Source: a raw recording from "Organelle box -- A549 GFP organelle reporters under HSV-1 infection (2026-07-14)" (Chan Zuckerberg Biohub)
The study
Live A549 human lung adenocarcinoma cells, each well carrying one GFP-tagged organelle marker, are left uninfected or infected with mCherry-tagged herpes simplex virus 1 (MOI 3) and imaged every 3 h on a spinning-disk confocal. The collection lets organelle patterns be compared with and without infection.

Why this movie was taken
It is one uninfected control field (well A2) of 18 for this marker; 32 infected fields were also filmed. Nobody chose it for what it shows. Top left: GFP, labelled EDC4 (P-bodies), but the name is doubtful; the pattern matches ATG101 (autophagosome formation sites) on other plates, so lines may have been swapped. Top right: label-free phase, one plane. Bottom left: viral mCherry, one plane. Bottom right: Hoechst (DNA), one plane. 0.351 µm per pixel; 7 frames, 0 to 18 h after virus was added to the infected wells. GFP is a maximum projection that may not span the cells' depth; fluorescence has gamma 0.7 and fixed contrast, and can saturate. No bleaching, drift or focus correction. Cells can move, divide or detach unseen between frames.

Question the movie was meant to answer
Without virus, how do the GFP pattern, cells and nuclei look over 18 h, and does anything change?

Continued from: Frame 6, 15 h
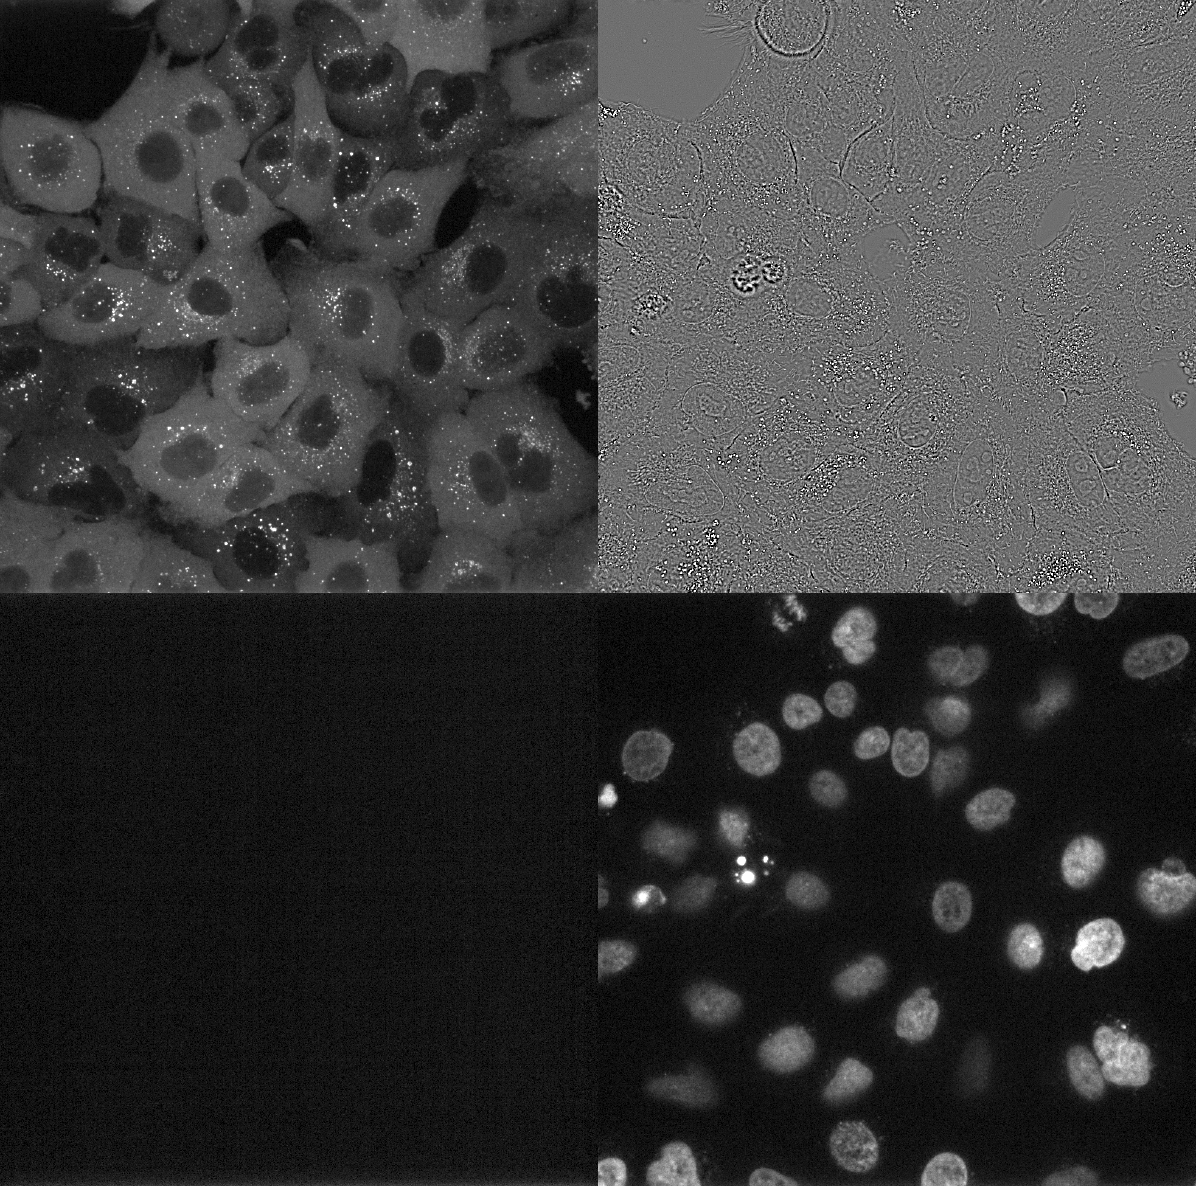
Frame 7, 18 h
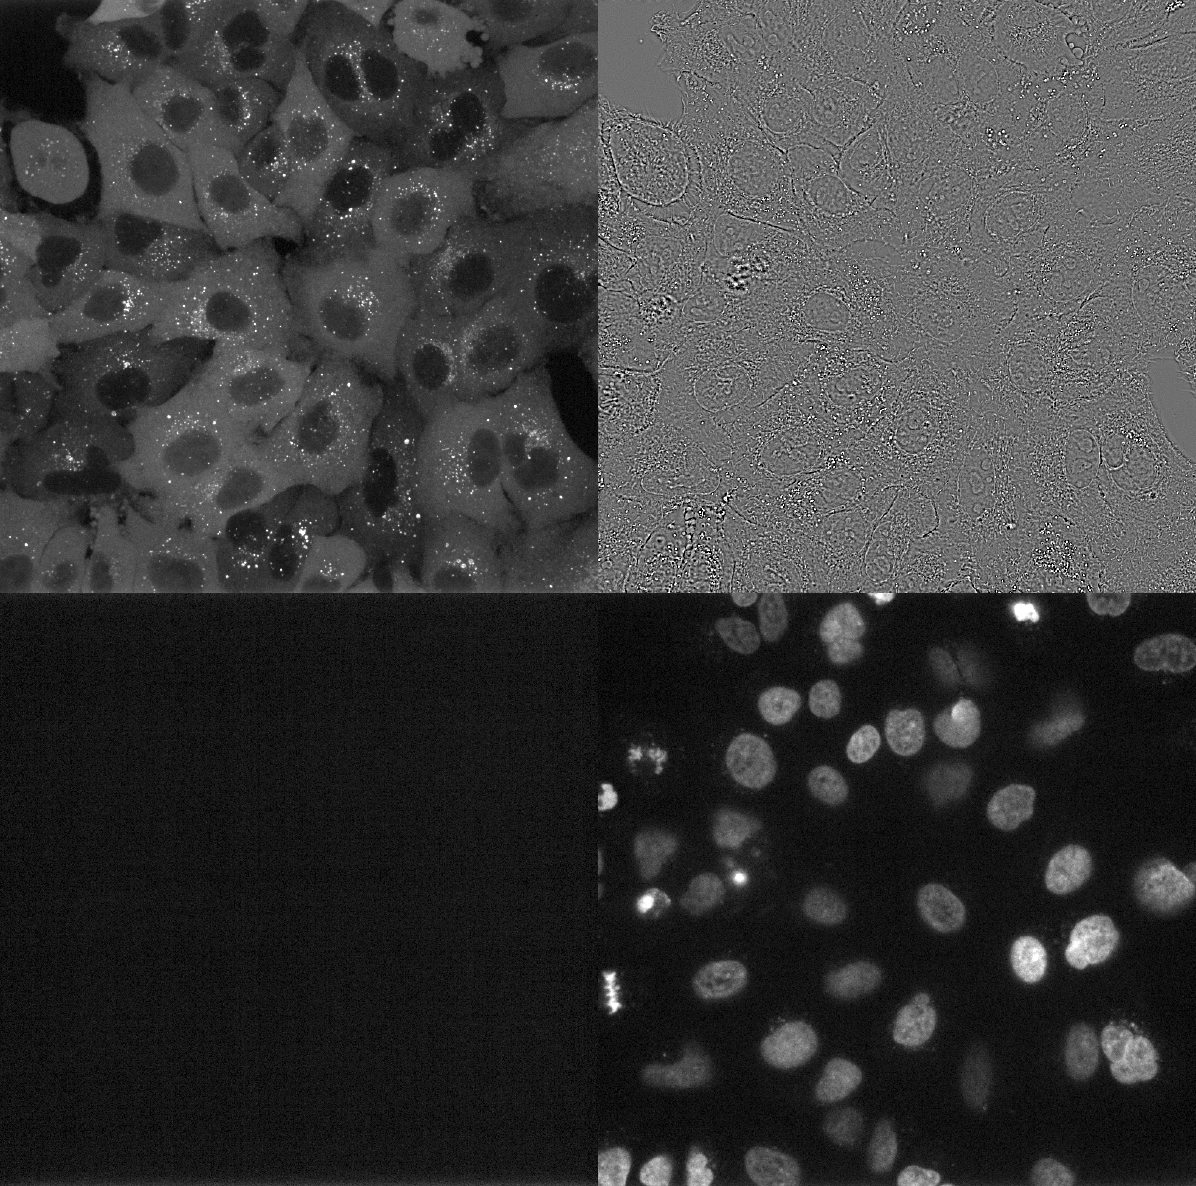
The uninfected sheet is still dividing at 18 h. The rounded cell at the top edge has become two spread daughters with compact nuclei and fresh puncta. The puncta-rich cell at the bottom, whose speckled chromatin at 15 h was probably prophase, has also divided into cells with nuclei about half the area, which keep conspicuous puncta. A lower-left cell has probably divided too. The isolated upper-left cell has rounded, its chromosomes in ragged clumps and its GFP mostly diffuse across the former nuclear area; about a third of its punctate signal remains, so mitotic loss of puncta can be partial. A cell at the left edge is in metaphase, also with few puncta.

The upper-sheet pair still shows two nuclei within one outline, now with a band of puncta between them, which favours a binucleate cell after failed cytokinesis without proving it. A top-right cell has contracted and blebbed around a bright, irregular DNA clump; abnormal mitosis or early apoptosis are both possible. The older apoptotic debris shows fewer bright DNA balls, through degradation or loss of focus.

Cells now cover about 96% of the field and have nearly closed the central gaps. Interphase puncta persist, and their summed signal matches that at 3 h, so after the early drop the baseline is cell-cycle turnover of puncta in a filling sheet, with marker identity unresolved. mCherry stays dark.

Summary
These uninfected A549 cells behaved as a mostly healthy, proliferating epithelial sheet. Between 0 and 6 h they flattened and spread onto open substrate, probably by actin-driven protrusion and new adhesion. Spreading, migration and division raised cover from about 60% of the field at 0 h to 78% at 6 h and 96% at 18 h. The first completed division appeared at 9 h, a metaphase at 12 h, and further divisions or mitotic cells at 15 and 18 h. Bright condensed DNA bodies, probably dead cells, were present from the first frame. One crumpled cell visible at 0 and 3 h became bodies packed with condensed DNA by 6 h, an apparent apoptosis whose remains persisted, partly degraded or out of focus, to 18 h.

The GFP-tagged protein kept two pools throughout: a diffuse cytoplasmic one, largely excluded from interphase nuclei, and puncta often gathered beside the nucleus. Summed punctate signal fell by about 40% from 0 to 3 h, then stayed within about 10%. Rounded mitotic cells at 12, 15 and 18 h held mostly diffuse GFP, with about a tenth to a third of their previous punctate signal; it entered the former nuclear area once the envelope had opened. Respread daughters carried puncta again within one 3 h interval.

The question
The movie answers this partly. Without virus, the GFP pattern stays recognisable for 18 h. Its one sheet-wide change is the early drop in puncta, while the diffuse pool's field total did not fall, which argues against bleaching. Two other uninfected fields also lost about a quarter of their punctate signal in that interval, but a third, from another well, gained about half. The drop is therefore not a dependable control behaviour, and recovery from handling cannot be separated from focus or projection depth at the first time point. After 3 h the totals were roughly steady in all four fields, so the clearest changes follow mitosis. Cells become flatter and more crowded, and several nuclei smoother (0 versus 6 h), while division and occasional death continue. mCherry stays dark in every frame; the same measurement rises clearly from 9 h in an infected field. In that infected field cover also fell from about 69% to 37%, so the filling of this sheet is a useful contrast. Four control fields in two wells remain a small sample, and uncertain marker identity prevents calling this P-body or autophagy stability.

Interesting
1. Puncta disperse in mitosis and return in daughters (12 to 18 h). P-bodies do this in live imaging [PMC3534667], and CDK1 is reported to repress autophagosome initiation in mitosis [PMC7138195], though mitotic autophagy is disputed [PMC7282624]. I am fairly confident of the pattern, but not the mechanism, since rounding can carry puncta beyond the projected depth. Image full z-stacks every few minutes, co-label DCP1A and FIP200, and compare cycloheximide (disperses P-bodies) with Torin (induces autophagy sites).

2. The tethered cell with clumped DNA at 0 h respread and probably became the cell with the strongly lobed nucleus at lower right, which persisted to 18 h without visible division. It may have slipped out of mitosis or missegregated chromosomes. In the upper sheet, two cells separate at 12 h share one outline with two nuclei at 15 and 18 h, suggesting failed cytokinesis. Confidence is moderate, as the first cell's history is unseen and overlapping daughters could mimic the second. Track H2B and a membrane marker from before division, stain lamin, and measure p53/p21.

3. Small Hoechst-positive specks surround several nuclei (clear at 6 and 9 h). They could be mitochondrial DNA, micronuclei, lysosomal dye, engulfed DNA or mycoplasma. Their presence is fairly certain, their identity is not. Test with mycoplasma PCR, TFAM, lamin and LAMP1 staining, and DNase treatment of fixed cells.

